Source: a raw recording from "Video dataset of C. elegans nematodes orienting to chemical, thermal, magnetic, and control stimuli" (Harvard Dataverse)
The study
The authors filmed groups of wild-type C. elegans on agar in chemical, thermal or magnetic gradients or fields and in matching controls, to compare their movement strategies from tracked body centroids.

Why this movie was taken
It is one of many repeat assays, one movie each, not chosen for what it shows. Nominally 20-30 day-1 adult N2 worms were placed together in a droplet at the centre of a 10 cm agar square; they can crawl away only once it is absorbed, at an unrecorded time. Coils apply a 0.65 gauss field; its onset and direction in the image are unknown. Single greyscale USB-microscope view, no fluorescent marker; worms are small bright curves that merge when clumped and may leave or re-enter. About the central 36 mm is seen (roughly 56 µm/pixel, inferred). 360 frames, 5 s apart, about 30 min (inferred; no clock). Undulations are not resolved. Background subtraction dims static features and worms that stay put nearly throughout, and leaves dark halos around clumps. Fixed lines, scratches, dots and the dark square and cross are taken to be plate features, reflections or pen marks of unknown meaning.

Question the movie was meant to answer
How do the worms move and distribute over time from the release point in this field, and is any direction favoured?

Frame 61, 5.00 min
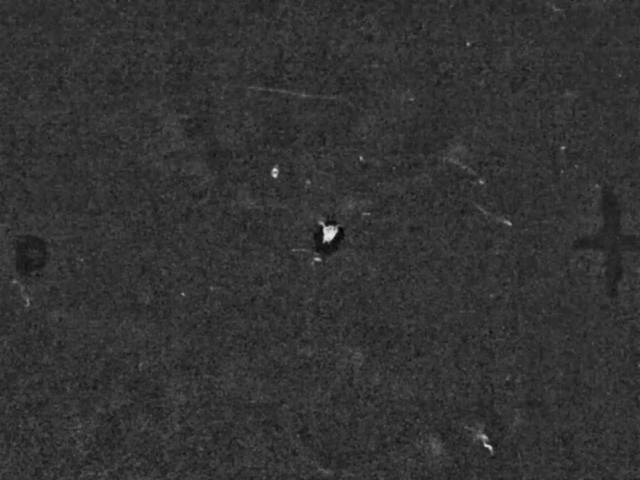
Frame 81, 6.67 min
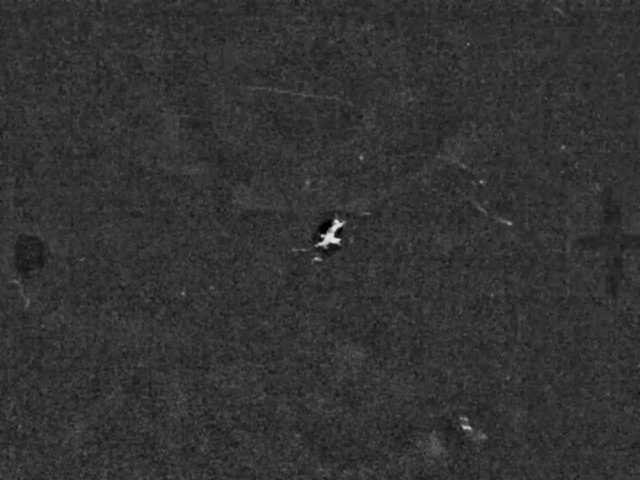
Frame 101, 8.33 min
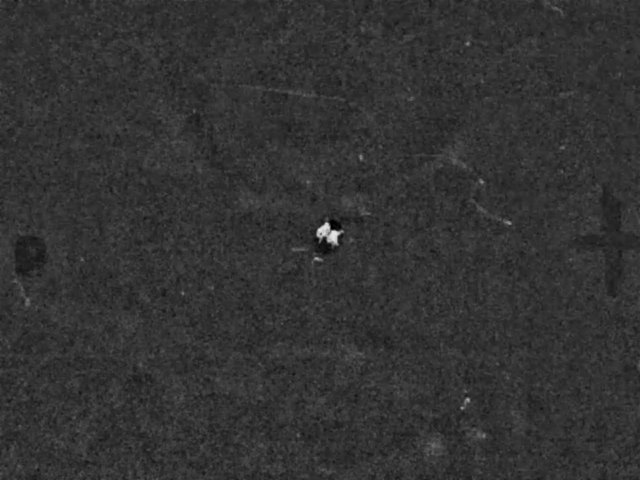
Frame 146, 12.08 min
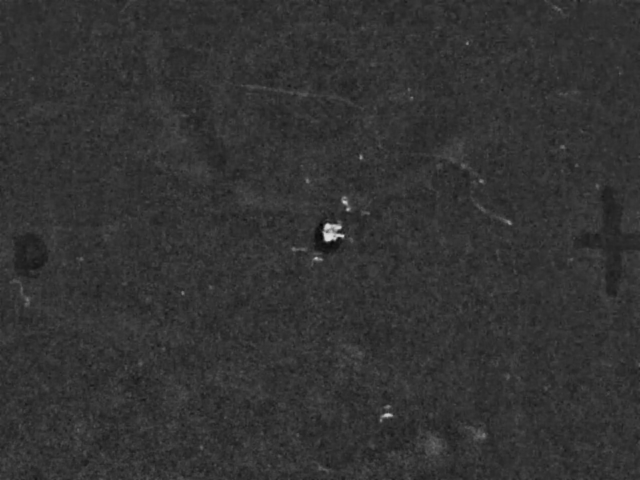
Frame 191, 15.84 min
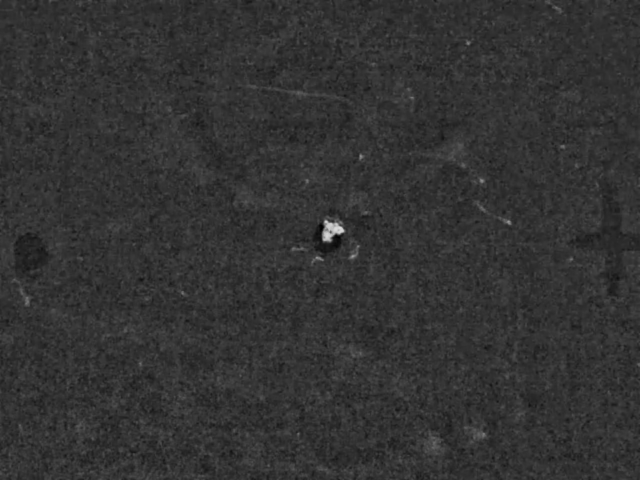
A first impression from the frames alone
Nearly every worm followed out of the clump before about 25 min came back to it. Seen: separate worms reached open agar and touched the clump again at about 5.7, 13.1, 16.75, 21.6 and 25.0 min. One had been nearly 4 mm from the patch, and one had been free for over a minute. One leaver, at 23.8 min, was lost from view instead. Established: local search after food removal is rich in turns. Inference: so many returns from millimetres away could be more than liquid capture or chance. Possible causes are a gas or pheromone gradient around the clump, retracing of the worm's own track, or plain local search. The background does not predict that the release point acts as a temporary home.

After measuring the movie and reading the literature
Few worms left early; most returns were short
In this film five worms outside the central clump came back to it by about 25 minutes, four of them from no more than about two millimetres off its edge, and across six films only 3 of 31 resolved longer trips ended in a return, about what empty spots of agar gave.

The decisive test, whether an intact early clump draws worms back, cannot be made in this movie: before 25 minutes only one resolved excursion passed 50 px, and it returned. What follows is the event check and a pooled test.

Frame-by-frame viewing and tracking show five returns in six events. Four reached only about 0.5 to 1.9 mm beyond the clump rim, often circling it; a worm is about 1 mm long. Only the 5.7 min worm came from farther, about 3.7 mm. It was already outside in frame 1 and stayed out for 330 s, so it was never followed out of the clump. The 23.8 min leaver vanished beside the rim, possibly also returning. Another free worm roamed the lower field, came no nearer than 6.6 mm and left.

Pooled over six movies, 3 of 31 resolved excursions past 75 px (4.2 mm from centre) came back, 0.10, against 0.12 for arbitrary spots on open agar; at 90 px it was 0.09 against 0.08. Walkers rebuilt from this movie's early steps return 75% of the time from the rim and 34% after passing 90 px, so five of five is unremarkable. Against this, the simulation overpredicts returns at open-agar spots, 17 of 48 excursions at 75 px end unresolved, and early and late times are mixed. A weak or early attraction is not excluded.

Close to the rim the results lean the other way. Sharp turns are about twice as frequent at 36-60 px as around dummy centres (0.20-0.24 against about 0.11), in worms heading toward the clump as well as away. Short returns are commoner, 11 of 38 against 0.17, with an interval over movies that includes zero. Contact, a liquid film or merging blobs could each do this. In the cancelled-field control 2 of 4 resolved events return after the clump has nearly emptied, against 1 of 6 before. Short returns occur in 4 of 5 other movies, including both controls, so the applied field is not needed.

The likely account is ordinary (inference; no liquid edge is visible): most worms stay in a wet or crowded clump until about 25 minutes, and the few outside turn near its edge and meet it again. Cluster-edge reversals and entry and exit of individuals are described by Ding et al., on food and more weakly in N2; off-food local search is also known. What would be new, similar turning around an N2 release clump off food, is not established. The preprint could not be found. Nothing here positively supports homing, track retracing or a long-range cue.

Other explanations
1. Turning caused at the clump edge or wet rim (contact, liquid film, short-range gas or pheromone within about 1-2 mm). For: doubled turn rate at 36-60 px and a non-significant excess of short returns. Against: turning is nearly as high in worms heading toward the clump; merged blobs make false turns. About 20%.
2. Longer-range attraction (gas, pheromone). Against: 3 of 31 returns past 75 px, equal to open agar; in the simulation, a bias gain of 0.2 raised this from 0.29 to 0.68 and 0.05 raised it to 0.40, but that simulation's baseline does not match the data. For: the single early deep excursion returned (1 of 1). An early-only effect is untested. About 8%.
3. Retracing its own track or homing by memory. Only one candidate, f61-68, whose outbound path was not filmed. Its first heading was about 26 degrees off and would pass near the rim; a random straight run from there has about a 13% chance of hitting the disc (inference). About 1%.
4. Pure tracking artefact. Rejected: returns visible by eye. False short 'returns' by merging remain possible.
5. Magnetic effect as a requirement. Short returns also occur in both controls opened (sham current, cancelled field). About 1%.

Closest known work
Nearest opened: PMC6522220 (Ding et al. 2019, passages). Individuals enter and leave clusters; cluster-edge reversals, density-dependent speed and taxis limited to about one worm length explain aggregation, and adhesion through a liquid film is mentioned. Same: turning at a cluster edge. Differs: on food, stronger in npr-1 than N2, no release droplet. Left as new: at most, that N2 off food around a release clump may do something similar within 1-2 mm, which is not established here.
PMC3818405 (opened passages): off-food paths tested against correlated random walks; many are more directional than random. Same: walk null. Differs: no clump, no return test.
PMC12310198 (opened, keywords returned no match; abstract) and PMC4358340 (abstract only): local search off food with many reorientations. Same: gives returns without a goal (inference). Differs: not about a clump.
PMC4525075 (opened passages): a related assay, worms carried in a 1 µl liquid NGM drop and released by wicking. No report of returns in the passages read.
PMC3254649 (abstract only): indole ascarosides attract hermaphrodites. A possible mechanism, not this result.

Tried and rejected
First tracker linked too tightly (14 px) and broke fast worms' tracks; replaced with 22 px plus velocity prediction. The first gate count kept near-stationary tracks, notably in LINMTX_2 (0.35 versus 0.18 at 50 px; 0.24 versus 0.15 at 60 px; 0.12 versus 0.15 at 75 px); dropping slow tracks and requiring dummy discs to be entered first gave 0.29 versus 0.17, 0.19 versus 0.13 and 0.10 versus 0.12. The two nulls disagree: simulated walkers return 0.29-0.32 at these gates; clump values lie between simulation and dummy at 50 and 60 px and below both at 75 px. The simulation mixes fast and slow worms and ignores long-lasting states; dummy counts overlap and are not independent. Unresolved tracks: 20 of 58 at 50 px, 17 of 48 at 75 px. 

Tests the claim needs that cannot be run here: single released worms, a cleared or moved clump, posture-resolved reversals at the rim, and enough early excursions in one movie. Not run: splitting every movie at its own time of dispersal, and a null matched for each worm's own speed state.

